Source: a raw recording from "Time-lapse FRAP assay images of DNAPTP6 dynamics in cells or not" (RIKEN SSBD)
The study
The authors examine DNAPTP6 (SPATS2L), an RNA-binding stress-granule protein that binds RNA G-quadruplexes (rG4). The movies in this set show cell-free condensates of purified protein by confocal microscopy: three FRAP recordings (protein alone, with the rG4 oligomer TERRA, or with the non-rG4 control mTERRA) and this one time-lapse without bleaching. The mouse strain and cell line listed in the archive belong to other experiments; no cells appear here.

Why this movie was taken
To examine droplet fusion. The acquisition name indicates 15 µM DNAPTP6 with 10% PEG 8000, a crowding agent. Grey is green-channel fluorescence, inferred to be fluorescein-labelled DNAPTP6. One confocal plane (20x/0.8), so droplets can enter or leave focus. 200 frames, 0 to 596.8 s, about 3 s apart by the file's timestamps (the archive lists 5 s). No bleach or other stimulus is recorded; temperature and time since mixing are unknown. The field is 10.6 µm wide, 51x51 pixels enlarged 8x, probably cropped and filtered by the authors, with no drift correction. Contrast is fixed; bright regions are saturated in the raw data, so flat white says nothing about internal structure.

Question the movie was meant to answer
How do the droplets behave over about 10 min, and what happens, if anything, when they come into contact?

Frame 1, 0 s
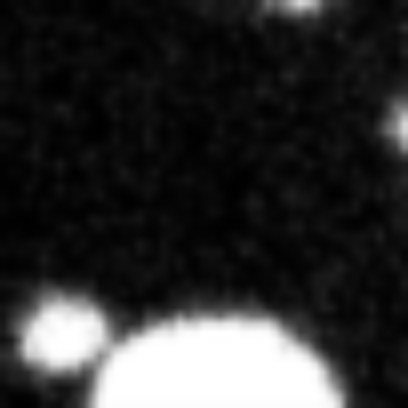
DNAPTP6 has separated into two phases: protein-rich condensates and a surrounding solution holding much less of it. No cells or added RNA are indicated here, so protein-protein contacts, strengthened by PEG crowding, probably hold the condensates together. In other RNA-binding proteins, many weak, short-lived contacts, often through disordered or charged regions, keep such assemblies liquid; molecules exchange with the solution, and surface tension rounds each droplet. When two liquid droplets touch, a neck forms and widens, and they relax into one sphere, lowering their surface area. Relaxation slows as viscosity rises or surface tension falls, and gel-like bodies may stick without merging. The recording tests which behaviour DNAPTP6 shows.

Phase separation is already well advanced at 0 s. A large condensate, over 6 µm across and cut off by the field edge, has a smoothly curved outline, and a roundish one about 2 µm across lies beside it; two more are partly in view. The rounding fits a liquid, though it could have been set earlier and does not prove fluidity now. The neighbouring pair almost touches, but a dimmer gap still separates them, with no broad neck; blur at this resolution could hide a thin bridge, or a contact above or below the plane. The solution between condensates is nearly dark, so labelled protein is strongly concentrated in the dense phase.

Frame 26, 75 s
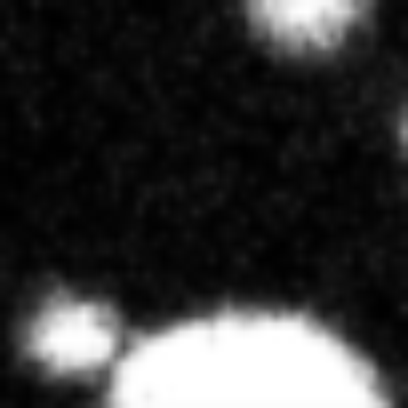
The neighbouring DNAPTP6 condensates stay separate: over 75 s the small droplet and the large one remain side by side with a dim gap and no widening neck. This does not yet argue against fluidity, because without confirmed contact, fusion has not been tested. A thin film of solution, or a contact area offset in depth, could keep them apart.

The droplets shift mostly the same way, and the one at the right margin slips almost out of view, so stage drift or bulk flow probably carries them. The upper droplet moves differently: by 12 s about 1 µm of it has entered the field, then it advances slowly. It may be drifting independently, or enlarging or merging out of view.

The large condensate's visible section also broadens, from roughly 6.5 to over 7 µm where the field cuts it. Growth or spreading on the glass could do this, but the small and upper droplets become dimmer and softer-edged, so a changing focal plane is at least as likely.

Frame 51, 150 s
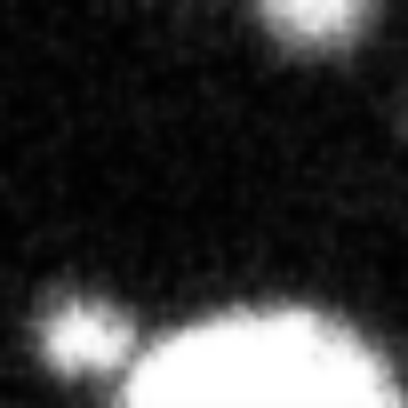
The DNAPTP6 condensates remain separate, and fusion has not visibly begun. The small droplet and the large condensate travel about 0.3 µm in the same direction, keeping their spacing. The dim gap partly fills at moments, around 90-99 s and again near 141-150 s, but no neck persists or widens. If a liquid bridge had formed, surface tension should pull it wider unless the protein were very viscous or gel-like. A remaining film of solution, or surfaces that meet only outside the plane, explains this equally well, so fluidity is still untested.

The large condensate's section broadens more slowly, from about 7.2 to 7.5 µm, and from about 135 s its far side reaches the edge of the field, so any further growth or spreading there would be hidden. The upper droplet now drifts roughly with the others, and the one at the margin has nearly gone. The upper droplet dims clearly and the small one slightly, while even the large condensate's rim softens, so focus change is likelier than protein loss from small droplets to the large one; some bleaching may add to the dimming.

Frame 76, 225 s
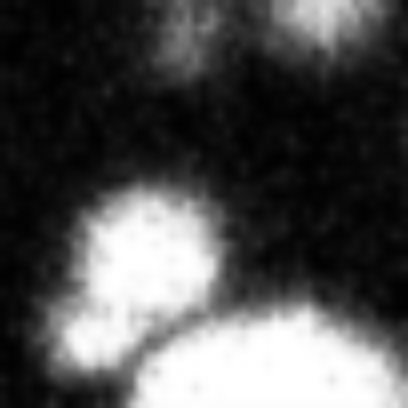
A third DNAPTP6 droplet enters the plane beside the other two, perhaps by sinking, since condensate droplets elsewhere fall under gravity (PMC8514506), although nothing here reports whether it comes from above or below. It starts as haze around 174-186 s, becomes a dim body roughly 3 µm across by 201 s, then brightens into a rounded droplet about 3.5 µm wide by 225 s. Growth in place is unlikely: the surrounding solution holds little protein, and the newcomer moves as it brightens. A fourth, still dim body appears near the upper droplet from about 165 s, so droplets keep arriving from other depths.

At 213 s the third droplet overlaps both neighbours, but by 225 s a dim gap separates it from the large condensate, so that overlap was probably at different depths, or a contact that did not fuse. It may have slid off the large condensate's curved flank.

A bright bridge over 1 µm wide now links it to the small droplet. This is the best candidate yet for a fusion neck, though blurred overlap could mimic one. If they are joined and liquid, the waist should widen and the pair should round up.

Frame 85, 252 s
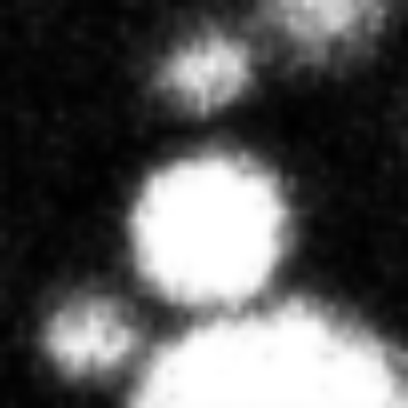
The third DNAPTP6 droplet parts from the small one without fusing. Their bridge thins by 234 s and a dark gap replaces it by 240 s, leaving the small droplet in place at roughly its former size. A liquid neck should widen, not break, so my fusion candidate at 225 s was probably overlap at different depths, or contact that never became a joined interface.

The newcomer moves about 1.6 µm along the large condensate's flank and meets it more fully: from 231 s their signals join, and at 237 s a bright bridge over 2 µm wide makes them look like one body. The bridge then narrows to about 1 µm by 243-246 s, and a dim gap returns by 252 s. So broad an apparent neck closing within seconds means the surfaces never truly joined. A film of crowded solution may have had no time to drain, the surfaces may resist merging, or they were offset in depth. This does not establish a gel.

The newcomer's section becomes nearly circular and about 4 µm wide, probably as its equator nears the plane. The dim fourth body sharpens into a droplet about 2 µm wide and wanders between about 0.8 and 1.6 µm from it from 237 s, an independent motion suggesting that it is freely suspended.

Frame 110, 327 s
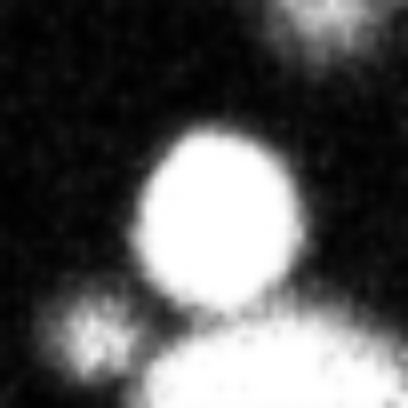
The fourth DNAPTP6 droplet fuses with the third, the first clear evidence that these condensates are liquid. It first brushes the dim upper droplet at about 258-264 s and separates again without joining. It then sharpens to about 2.3 µm wide and meets the third droplet at 273-276 s. This neck only widens, from about 0.6 µm at 273 s to 1.9 µm at 282 s, and by 288 s the two form one pear-shaped body, about 5.7 µm long. Surface tension shortens it to about 4.9 µm by 303 s, then relaxation slows; at 327 s it is still slightly elongated, roughly 4.7 by 4.4 µm. A combined sphere would be about 4.3 µm wide, so the size roughly fits simple merging.

Rounding over tens of seconds suggests protein contacts that rearrange but give high viscosity relative to surface tension.

The third droplet also overlaps the large condensate at 270-276 s, yet a dim gap returns by 288 s, perhaps as the fusing neck pulls it away, and a brighter overlap at 315-324 s again does not last. Since its surface can merge, the failures more likely reflect depth offset or an undrained film than a general resistance to fusion.

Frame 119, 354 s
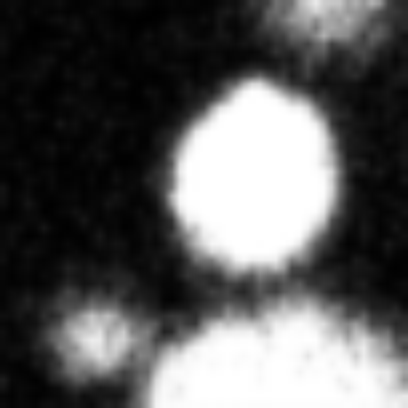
The merged DNAPTP6 droplet stops rounding up: at 354 s it is still about 5.0 by 4.3 µm, no rounder than at 327 s, with a tapered end that sharpens and blunts between frames. Surface tension should keep erasing this shape in a simple liquid, especially after the fast early shortening. The plateau may mean that protein contacts inside rearrange slowly, making the material viscoelastic. Flow past the droplet, its rotation, or another droplet merging out of plane could also keep it elongated. So the fusion shows that the condensates can flow, but not that they are simple liquids.

The droplet lingers against the large condensate's rim until about 342 s, linked only by dim signal, then moves away, leaving a clear gap of about 0.7 µm by 354 s. It travels about 1.4 µm overall while its neighbours barely move, so it is probably freely suspended and carried by local flow. No liquid neck had joined the two, and the large condensate's blurred rim suggests their surfaces lay at different depths.

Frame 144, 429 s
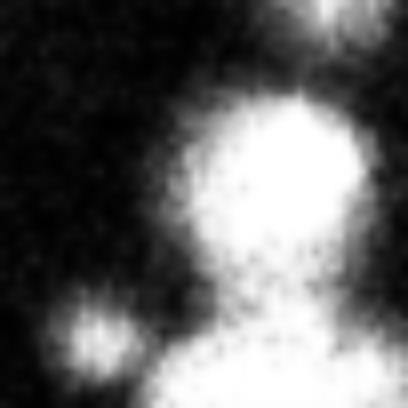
The merged DNAPTP6 droplet may now be fusing with the large condensate. A clear gap persists through 378 s, then a narrow, dim link crosses it at 390 s. The link becomes a waist roughly 2 µm wide by 405-417 s and about 3 µm by 429 s. Earlier bridges broke, whereas this one keeps widening, as surface tension would make a liquid neck do. It takes tens of seconds, which would fit a viscous material.

The two bodies have hardly drawn together, however, and the droplet's rim blurs as the link brightens, its sharp bright part shrinking from about 12 to 10 µm² between 390 and 426 s. The droplet is probably moving partly out of focus, the waist may lie outside the plane, and overlap in depth remains possible; continued widening and shortening would settle it.

Before contact, the droplet does not round up. Its tapered end swings to one side at about 363-378 s, so it probably rotates or is turned by flow, while its section stays about 4.9 by 4.4 µm. From 384 s the section enlarges, to about 5.1 by 4.7 µm at 390 s. The enlargement could reflect spreading, focus change or hidden merging.

The small droplet stays separate.

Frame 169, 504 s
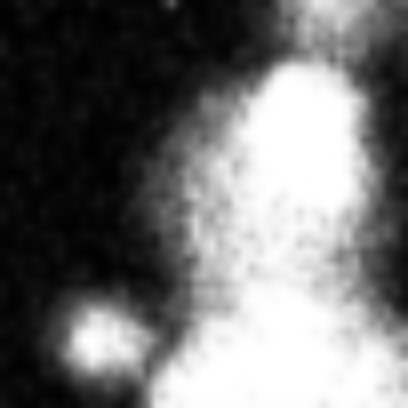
The merged DNAPTP6 droplet's bright part becomes two lobes and then one again, so a second fusion is possible but not shown. By 453 s a bulge appears on its far side, and at 459-474 s it is a lobe about 2 µm wide behind an equally broad waist. A liquid should not bud spontaneously, because that adds surface, so this is probably a separate droplet that had lain above or below it. The waist pinches to a dim notch under 1 µm wide at 480-483 s, then refills to about 2.2 µm by 498 s, and by 504 s one egg-shaped body remains. The pair shortens from about 5.4 to 4 µm within 24 s, a pace like the earlier fusion. Yet a liquid neck should not narrow once it has widened, so the early waist was probably overlap in depth, and sliding back into overlap could explain the later merging too.

The lobe also reaches the dim upper droplet: a link brightens from 459 s, is strongest around 480-492 s, and weakens by 504 s without settling into a join.

Fusion with the large condensate, which I thought possible at 429 s, is now less certain. The link widens to about 4 µm, but stays dimmer and mottled, and the bodies do not draw together. The broad, dim flank around the brighter body suggests droplets stacked in depth, with the older one partly out of focus or spreading on the glass. A slow, partly hidden fusion remains possible.

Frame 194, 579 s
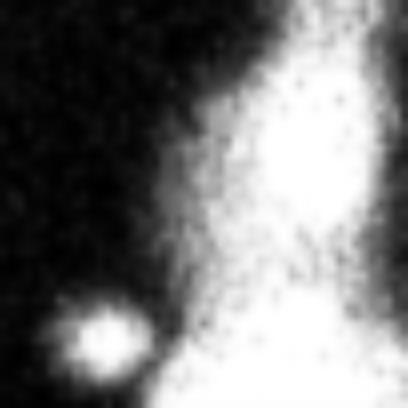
The merged DNAPTP6 droplet strengthens its link with the upper one again, but fusion is not established. The link is weakest at about 504-519 s, where it is 1 µm wide or less, then brightens and broadens to about 2 µm by 534 s and 2.3 µm by 579 s. The merged droplet's edge advances about 0.4 µm toward it by 540 s, and no clear boundary remains by 567-579 s. A widening neck fits this, but the droplet's top becomes mottled as the link brightens, so overlap in depth or changing focus remains possible.

The egg-shaped body also fails to round up, which gives no support to a fusion at 504 s, unless the new link is pulling on it. The waist beside the large condensate stays near 4 µm without drawing the two together. In simple liquids, rounding time grows roughly with size, so a joined pair this large should probably have shortened visibly over 150 s. Stacked droplets, adhesion to the glass or slowly rearranging protein contacts could explain this.

The small droplet keeps its size and its dim gap and even brightens, as if returning toward focus, showing no clear loss of protein to its larger neighbour.

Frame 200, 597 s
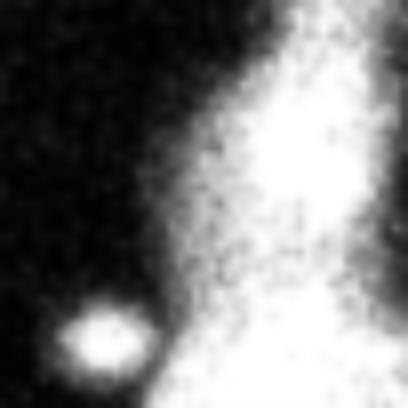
The DNAPTP6 assembly barely changes in the last 18 s. The merged droplet stays linked to the upper one and to the large condensate, but neither connection clearly widens: the upper link stays near 2.3 µm and the lower waist near 4 µm. The bright body remains elongated and the dim flank persists, with only frame-to-frame flicker at its edge. Without further shortening, joined but slowly relaxing droplets cannot be told from droplets stacked in depth or held by the glass.

The small droplet ends separate and about 2 µm wide after nearly 10 min beside a much larger neighbour, so any coarsening by protein transfer through the solution is too slow to see here.

Overall, the third and fourth droplets' fusion remains the clear case, showing that DNAPTP6 condensates can flow and merge under surface tension. Proximity or apparent contact often did not lead to fusion, probably because of undrained films or depth offsets. The late stalled shapes leave slower, viscoelastic behaviour possible but unproven.

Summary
DNAPTP6 condensates are protein-dense droplets, probably held together by weak protein-protein contacts that PEG crowding strengthens. Phase separation is already advanced at 0 s, when rounded condensates sit in nearly dark solution. A small droplet and a large condensate then stay side by side without merging. A third droplet enters the plane at about 174-225 s, overlaps both neighbours, and separates from the small one by 240 s. At 237 s a broad bright bridge joins it to the large condensate, but a gap returns by 252 s. A fourth droplet meets the third at 273-276 s. Their neck only widens and is gone by 288 s, and surface tension shortens the pair from about 5.7 to 4.9 µm by 303 s, leaving it slightly elongated from then on. From 390 s the merged droplet links to the large condensate through a widening waist. A second bright lobe appears beside it by 459 s, pinches off to a notch at 480-483 s and is absorbed into one outline by 504 s. A link to the upper droplet forms from 459 s, weakens at 504-519 s and strengthens by 579 s. These late links stop changing by 597 s without the bodies rounding up. Stacking in depth, glass adhesion or slow relaxation could each explain that.

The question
The movie answers partly. DNAPTP6 droplets can fuse like a liquid: the third and fourth show contact, steady neck widening and shortening at 273-303 s, with near-rounding by 327 s. The 480-504 s merger is only possible, because its waist narrowed before it filled, as overlap in depth would allow and a liquid neck should not. Apparent contact often does not lead to fusion: the bridge at 225 s breaks by 240 s, the broader one at 237 s is gone by 252 s, the fourth droplet brushes the upper one at 258-264 s and leaves, and the small droplet still lies beside the large condensate at 597 s. Depth offset or an undrained film could explain these failures. The links present at 504-597 s do not establish fusion. One focal plane, saturation and few events leave viscosity and ageing unresolved.

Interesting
1. The clear fusion starts fast, then slows. The shape relaxes with a time of about 8-17 s, depending on whether the end state is taken as a sphere or the slightly elongated plateau, or roughly 2-4 s per µm of final diameter. Four other condensate types took about 0.03-1.8 s at 3 µm radius (PMC8514506), so DNAPTP6 seems slow here. That work also shows that viscosity over surface tension can mispredict fusion time in viscoelastic condensates. Confidence is low to moderate, from one event between unequal droplets. Optical-tweezer fusions across droplet sizes and ages would separate simple-liquid from viscoelastic behaviour.

2. The small droplet stays about 2 µm wide beside a much larger condensate for nearly 10 min. It dims until about 430 s and then brightens, so focus change is likelier than bleaching or protein loss. Protein transfer through the dilute solution may be slow, or a surface layer may limit exchange or fusion. Confidence is high that it remains separate, low about the cause. Z-stacks would test true contact, and two-colour mixing would test exchange.

3. A broad, dimmer flank persists beside the brighter merged body from 504 to 597 s. It could be a DNAPTP6 layer spreading on glass, a less dense phase, or simply out-of-focus droplet. Confidence is low, with focus likeliest. Unsaturated three-dimensional imaging on passivated and untreated glass would distinguish these.

